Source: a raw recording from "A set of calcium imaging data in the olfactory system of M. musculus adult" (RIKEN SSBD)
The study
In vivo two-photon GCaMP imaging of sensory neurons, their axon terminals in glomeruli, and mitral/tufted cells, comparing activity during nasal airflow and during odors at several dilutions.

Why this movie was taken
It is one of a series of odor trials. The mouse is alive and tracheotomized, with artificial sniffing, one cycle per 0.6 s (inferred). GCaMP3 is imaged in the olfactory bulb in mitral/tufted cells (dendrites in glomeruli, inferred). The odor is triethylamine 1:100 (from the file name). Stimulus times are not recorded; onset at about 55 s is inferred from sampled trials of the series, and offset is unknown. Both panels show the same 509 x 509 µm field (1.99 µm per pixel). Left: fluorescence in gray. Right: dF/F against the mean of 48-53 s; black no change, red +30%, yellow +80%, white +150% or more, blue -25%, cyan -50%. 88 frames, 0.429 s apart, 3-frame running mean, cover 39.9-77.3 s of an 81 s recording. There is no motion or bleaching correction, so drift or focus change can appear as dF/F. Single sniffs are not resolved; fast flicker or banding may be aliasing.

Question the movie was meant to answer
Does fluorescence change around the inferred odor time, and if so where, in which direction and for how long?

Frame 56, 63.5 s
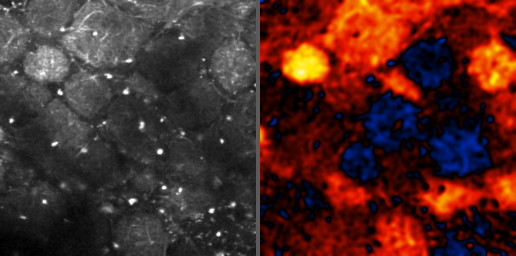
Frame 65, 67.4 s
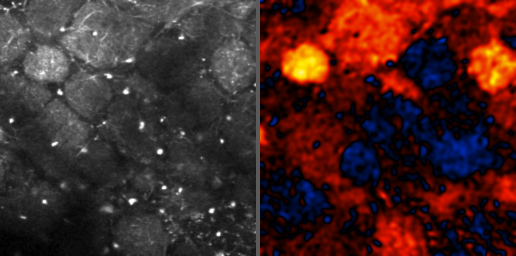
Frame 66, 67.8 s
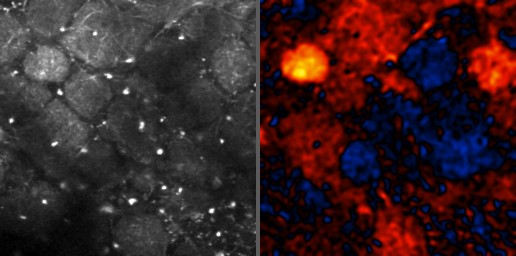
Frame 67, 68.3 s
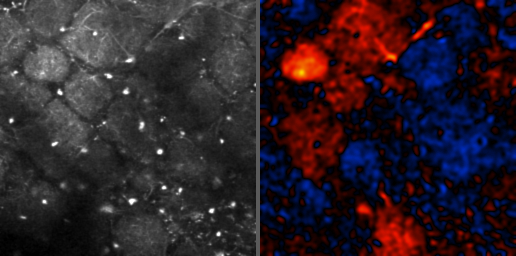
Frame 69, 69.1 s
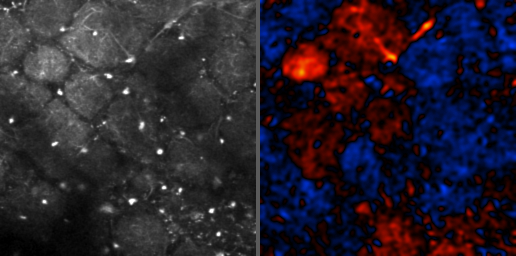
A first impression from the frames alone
Weak responders appear to re-brighten as the strongest channels collapse, like an OFF response. Seen: the large glomerulus loses most of its rise within seconds of odor onset and is only faintly above reference at about 63-65 s. At 67.4-68.7 s it again stands out with a glomerular outline, and the smaller neighbour also looks stronger at 68.7 s, while the leader, its counterpart and the strand-bearing glomerulus fall. Both then fade by about 70-72 s. The notes describe these glomeruli only as holding steady at offset. Inference: release from inhibition that had been held up by the strong channels, relief from presynaptic inhibition, or return to a less adapted part of a receptor's dose curve as odor dilutes. A shared focus or brightness change is less likely because adjacent domains move in opposite directions, but local depth change is possible. The size is judged by eye.

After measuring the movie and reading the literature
Two glomeruli fade late after odor ends
When the odor signal ends, two weakly active glomeruli of the mouse olfactory bulb fade about one to three seconds later than a strong reference glomerulus in three of three trials from one field, but only the smaller one brightens first, by a few percent and clearly in just one trial.

Two tests go against the finding. The large glomerulus does not reliably re-brighten, and weak glomeruli as a class do not outlast strong ones.

When triethylamine's signal ends near 68 s, the leader and its counterpart fall almost together. The two named glomeruli fall later in three of three trials: the small one by 1.7-2.0 s, the large one by 1.0-3.0 s relative to the counterpart. The small one's delay survived every shift of region and reference window; the large one's could not be scored in 19 of 60 tests in trial 1, where little signal was left. A strong, strand-bearing glomerulus also falls late in two trials. Over a grid of 127-145 patches per trial, weak patches had no consistent delay. So the late fall belongs to particular glomeruli, not to weak channels in general.

The return of brightness is mostly a visual impression. In the main trial the large glomerulus sinks to about 10% at 62 s and climbs during the odor to 21% at 67.8 s, before the strong channels collapse. Its aligned rise averages 0.8 points, inside its null, and changes sign when the window moves by one frame. The small glomerulus rises in three of three trials, by 2.1, 6.8 and 0.9 points, clearly only in trial 1, and its plateau swings in the main trial are as large. The method can see a real offset rise: a third glomerulus goes from about -8% to +8% in all three trials.

The movie is a three-frame average without depth correction. A simulated fall passed through the same average never rises above its plateau, and all regions share the filter, so averaging did not make the bump or the difference in timing, though it blurs both. Sideways movement is nearly flat at that time. Sharpness falls 2-4%, so a small depth effect remains possible, as does sniff aliasing for the bump.

The cause is untested. Slow, glomerulus-specific offset is the simplest reading, and prolonged glutamate signals after odor are already described (PMC8059884). Easing inhibition or a non-monotonic dose curve would fit glomeruli that burst at onset and then sag, and such dose curves are common (PMC11908152), but no dilution series, input imaging, blockers or valve trace of this field exists here. OFF responses are known in juxtaglomerular cells (PMC3578271). The source paper and its Figure S4 could not be read. What is left as new is narrow: one field, two late-fading glomeruli, and a few-point rise in one of them.

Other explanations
1. Retracing of a non-monotonic dose curve, or easing of inhibition as odor clears (the reader's proposal): about 25%. For: both glomeruli have a strong onset transient and a low plateau; increasing-then-decreasing M/T glomeruli are common (PMC11908152); small rises in 3 of 3. Against: the grid shows no consistent link between a low plateau/peak ratio and late fall; large rises before offset in T2 and not reliably at offset; PMC11908152 says its decrease is not rapid adaptation. Needs a dilution series, sensory-axon imaging and blockers, none of which could be run here.

2. Chance or sniff aliasing (calculated beat about 1.5 s) accounting for the rise: about 20%. For: 11-22% swings of small in T2; rise depends on window. Against: recurrence near offset in 3 trials, and it cannot explain the late fall.

3. Focus change or scattered light: about 5%. For: sharpness falls 2-4%, z unmeasured. Against: displacement nearly flat, repeats agree, and light scattered from strong neighbours would fall with them.

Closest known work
Nearest: PMC8059884 (opened passages). Same: glomerulus-specific time courses in mouse, with onset transients and prolonged increases returning slowly after offset. Differs: glutamate sensor on M/T dendrites rather than calcium, shorter odors. Left as new: only that two particular glomeruli fade late to triethylamine in calcium, and a possible few-point rise in one.

PMC11908152 (opened passages). Same: M/T glomeruli whose response falls at higher concentration. Differs: awake mice, other odors, no offset analysis in the passages read.

PMC3578271 (opened passages). Same: OFF responses in the mouse glomerular layer, tested with stimulus duration. Differs: juxtaglomerular cell bodies, synthetic dyes, 15% threshold, which this rise would not reach.

PMC4219419, PMC8127944, PMC7073388 (opened passages): no matching offset rise found; PMC8127944 excludes onset and offset periods from its analysis.

PMC8578712, PMC5890244, PMC3610170 (abstract openings only): diverse M/T or input time courses.

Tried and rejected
- A general rule that weak glomeruli outlast strong ones (my own earlier title): the grid of 127-145 patches per trial shows no consistent relation.
- An OFF rise in the large glomerulus: mean 0.8 within null, sign depends on window.
- The 3-frame running mean as the source of a bump: a simulated exponential fall filtered this way never rises above its plateau, and all ROIs share the filter. It does blur timing by about one frame.
- In-plane drift: nearly flat over 61-69 s.
- Surround subtraction enlarges both bumps but is not used as evidence, because the factor of 0.5 is arbitrary and a falling surround creates a rise by itself.
- Inter-trial map correlation of 0.91-0.94 is not used, because falling glomeruli dominate it.

